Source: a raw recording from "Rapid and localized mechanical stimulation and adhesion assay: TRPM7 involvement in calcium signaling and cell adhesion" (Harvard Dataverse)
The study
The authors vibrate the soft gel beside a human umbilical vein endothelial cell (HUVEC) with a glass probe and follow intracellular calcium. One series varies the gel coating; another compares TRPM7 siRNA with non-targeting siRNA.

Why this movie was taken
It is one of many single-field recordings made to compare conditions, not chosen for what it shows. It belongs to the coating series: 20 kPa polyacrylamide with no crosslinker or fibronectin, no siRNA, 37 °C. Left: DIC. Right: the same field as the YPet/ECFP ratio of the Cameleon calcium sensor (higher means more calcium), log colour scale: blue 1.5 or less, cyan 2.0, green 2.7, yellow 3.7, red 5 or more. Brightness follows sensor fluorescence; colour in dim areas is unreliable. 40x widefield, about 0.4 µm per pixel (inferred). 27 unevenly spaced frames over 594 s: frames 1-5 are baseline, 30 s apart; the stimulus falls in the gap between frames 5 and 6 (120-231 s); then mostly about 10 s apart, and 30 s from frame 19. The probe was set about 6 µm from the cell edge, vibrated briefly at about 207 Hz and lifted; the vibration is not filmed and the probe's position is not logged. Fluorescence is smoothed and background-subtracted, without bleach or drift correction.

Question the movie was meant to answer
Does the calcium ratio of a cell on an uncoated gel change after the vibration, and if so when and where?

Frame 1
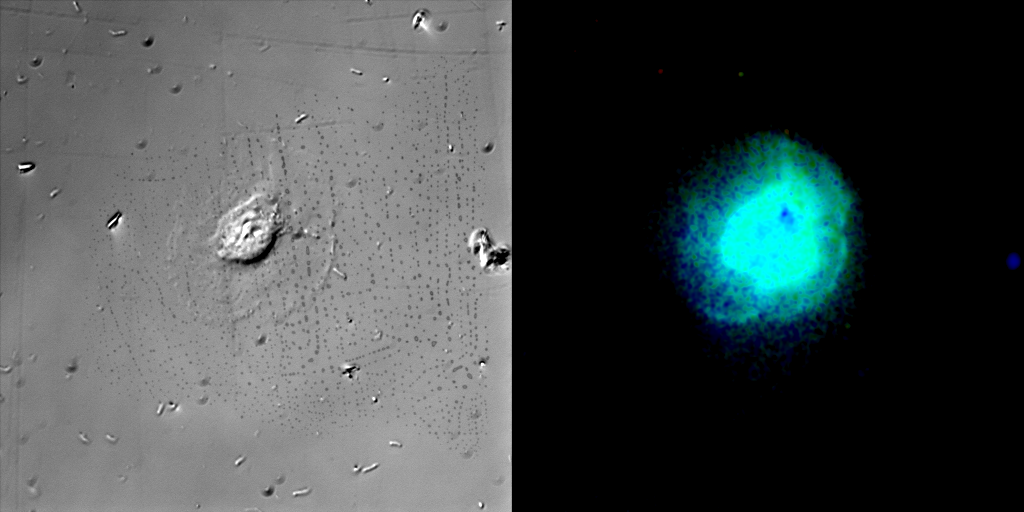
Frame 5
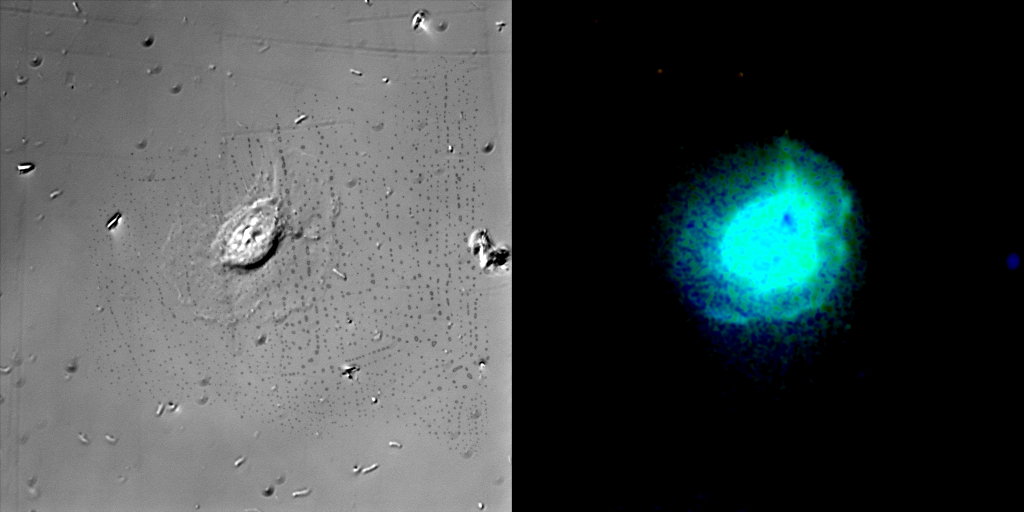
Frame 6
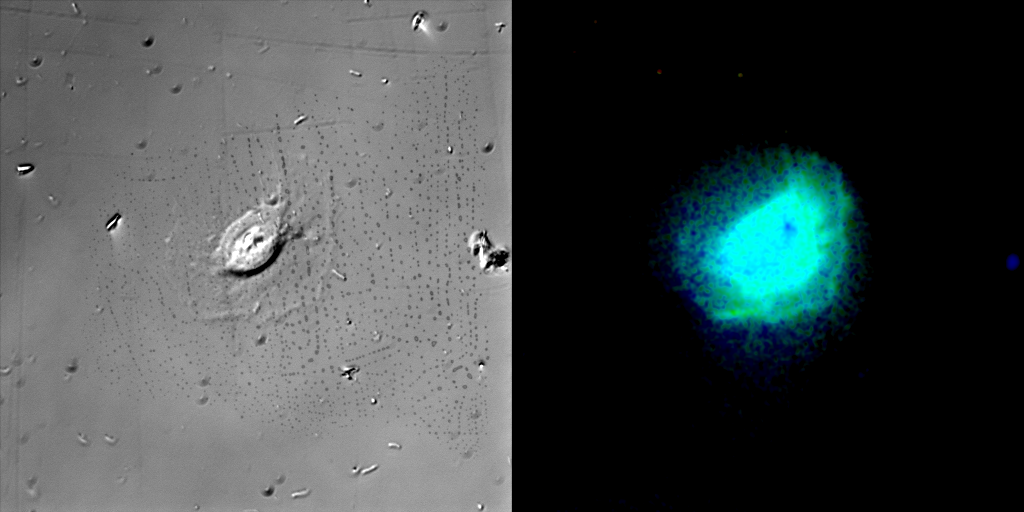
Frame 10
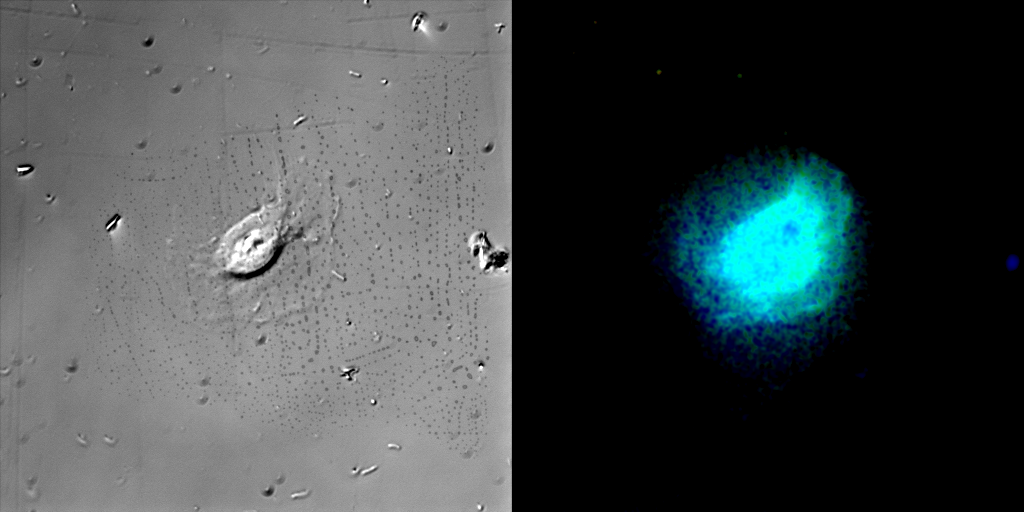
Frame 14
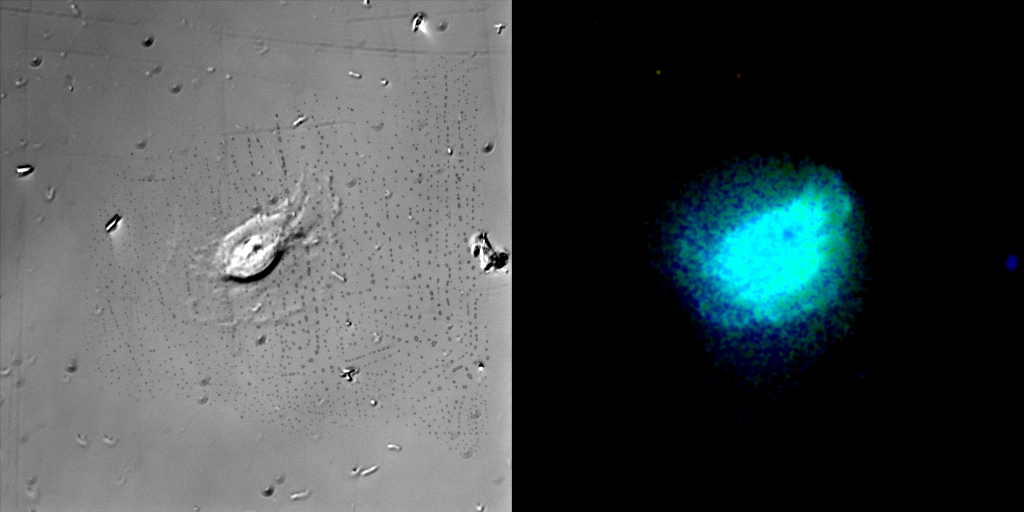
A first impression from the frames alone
Single-frame local ratio rise at one margin in the first image after the vibration. The frames show a higher Cameleon ratio along about 20 µm of the lower ridge in frame 6. It is gone in frame 7, about 4 s later by the background's clock, although the ridge stays visible, and no later ruffle raises the ratio this way. Calcium entry through the thin margin, with fast extrusion from its small volume, would fit. So would a spontaneous front flicker, or a ruffle or registration shift between the two channel exposures. The link to the vibration is inference, because the probe position is unknown and only one frame shows the rise.

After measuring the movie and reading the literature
Brief calcium rise at one cell edge
In the first picture after the gel beside it was vibrated, one edge of one blood-vessel cell on uncoated gel gave about 9% more calcium-sensor signal, gone 4 seconds later; this is probably a small, brief version of a local response the laboratory had already described, but where the probe stood was not recorded.

After the gel beside this endothelial cell was vibrated, the body stayed quiet but one margin did not. In the first image after the pause, the lower ridge and the skirt behind it rose from a Cameleon ratio of 1.95 to 2.13, and were back at 1.95 in the next image 4 s later. The region, about 45 by 20 um at the inferred scale, is wider than first described. The left and right skirts and the body did not rise, and the ridge stayed as the ratio fell. The observation holds, in one cell and one frame.

What cannot be tested comes first: the probe position is unlogged, no unvibrated cell was available, and there were no blockers or raw channels. So cause and mechanism are untested.

Channel alignment was the main worry. Frames 3, 4, 17 and 20 have tilts across the whole cell, as a 0.7-1 px shift between exposures would give, and frame 6 itself fits 0.56 px. By raw area or peak, frame 6 does not stand out from them. But it is one-signed, without a fall at the opposite edge, and cancelling it needs about 4-5 px. With tilts removed, 0 of 74 other frames in four movies match it, including 0 of 17 baseline frames. The channels move oppositely between frames 6 and 7 if brightness follows YPet or the sum, and two large calcium transients indicate that it does. A real local calcium change is about 80% likely.

No other movie repeats it (0 of 5). One uncoated cell shows a small diffuse first-frame rise, two cells show large global rises that would hide it, and two are equivocal.

The best reading is a weak local response to the vibration, about 65%. The group's 2011 study of coated-gel HUVECs found local responses near the probe in 20% of cells and tied responses to calcium entry. The source paper reports transient rises near the probe in most coated controls and the weakest responses on uncoated gel. Entry through a thin margin with fast extrusion is inference.

The link to the stimulus rests on timing. Two particles vanished below the cell in the gap, but in another cell such particles disagreed with the response side. Spontaneous traction-driven flickers favour cell edges, and 30 s baseline sampling could miss them. The authors noticed no flickers because imaging was slow. A vibration-evoked flicker remains possible, but one 9% frame cannot establish it.

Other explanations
1. Spontaneous margin flicker that fell in frame 6 (about 15%). For: peripheral flickers occur without external force (PMC6685976), and baseline sampling at 30 s is sparse. Against: 0 of 17 baseline frames and 0 of 57 later frames in the four testable movies show one as large. Zero of 17 still allows about 16% per frame, so this stays open.
2. Channel misregistration, or motion between the two exposures (about 12%). For: tilts in frames 3, 4, 17 and 20 (fitted 0.7-1 px, R2 0.3-0.5), and frame 6 fits 0.56 px. Against: a 1 px shift changes the patch by 1.6% and drops the top by 3.2%; cancelling +9% needs about 4-5 px, yet bands at the opposite edge change only -0.006 to +0.011. A shift may add a percent or so. A local movement of the ridge alone would not lift the broad zone behind it.
3. Ruffle, thickness or focus change (about 5%). Against: brightness stays in frame 7 while the ratio falls, and the channels move oppositely.
4. Background subtraction or dim-pixel error (about 3%). Against: other equally dim skirts do not rise; an offset model predicts 0.037 of the 0.084 observed.

Display processing (smoothing 1.5 px, hue quantisation, brightness clipping) cannot make a 45 x 20 um patch: the ROI has no saturated pixels and hue is well inside the scale. Per-frame background subtraction and channel alignment could in principle; they are rivals 2 and 3-4 above. The movie is not projected or averaged. The excerpt begins after an unfilmed gap, so onset is unseen.

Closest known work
PMC3203865 (opened; nearest): earlier version of the assay in HUVECs on fibronectin-coated gel, about 140 Hz horizontal vibration; 80% global and 20% local responses, local ones restricted to areas near the probe. EGTA abolished most responses; Gd3+, ML-7 and thapsigargin left mostly local ones. Same: local rise at one side of the cell after vibration. Left as new: uncoated gel, small size, and decay within about 4 s, in one cell, without a known probe position or drug tests.
PMC4422584 (opened; source paper): same assay and dataset; local transient rise near the probe, weakest on No Fn. Differs: no per-cell spatial description for No Fn, and says no flickers were noticed.
PMC6685976 (opened by passages): Piezo1 flickers driven by traction, more often at the cell periphery, without external force. Same: brief and local at the margin. Differs: spontaneous.
PMC11974816 (abstract opening only, not opened): TRPV4 calcium signalling and lamellipodia; related, no vibration mentioned in what I saw.

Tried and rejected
- Ranking single-frame changes by area alone: frame 6 (2,402 px) barely exceeds frame 20 (2,302 px), and frame 3 has a higher peak. Sign and tilt tests separate them.
- Percentile ranking in the first movie scan (0.081 in frame 6, against 0.066 and 0.064 in frames 4 and 20) was also not decisive.
- Tilt-removed test in movies with global rises (NOTREAT C7, NORMAL C1): frames next to a huge transient give large residuals (up to 4,698 px), so these movies were left out of the null of 74 frames.
- Displaced particles as a probe locator: disagrees with the response side in 0427 NOTREAT C5, and stage or lighting changes swamp it in several movies; a third particle at (56,195) flickers in most intervals.
- DIC block displacement for residual gel strain: no informative field.
- Fluorescent specks as alignment markers: none passed the threshold.
- Frame 5 to 6 brightness is useless for channel antiphase because the body moved toward the ridge in the gap.

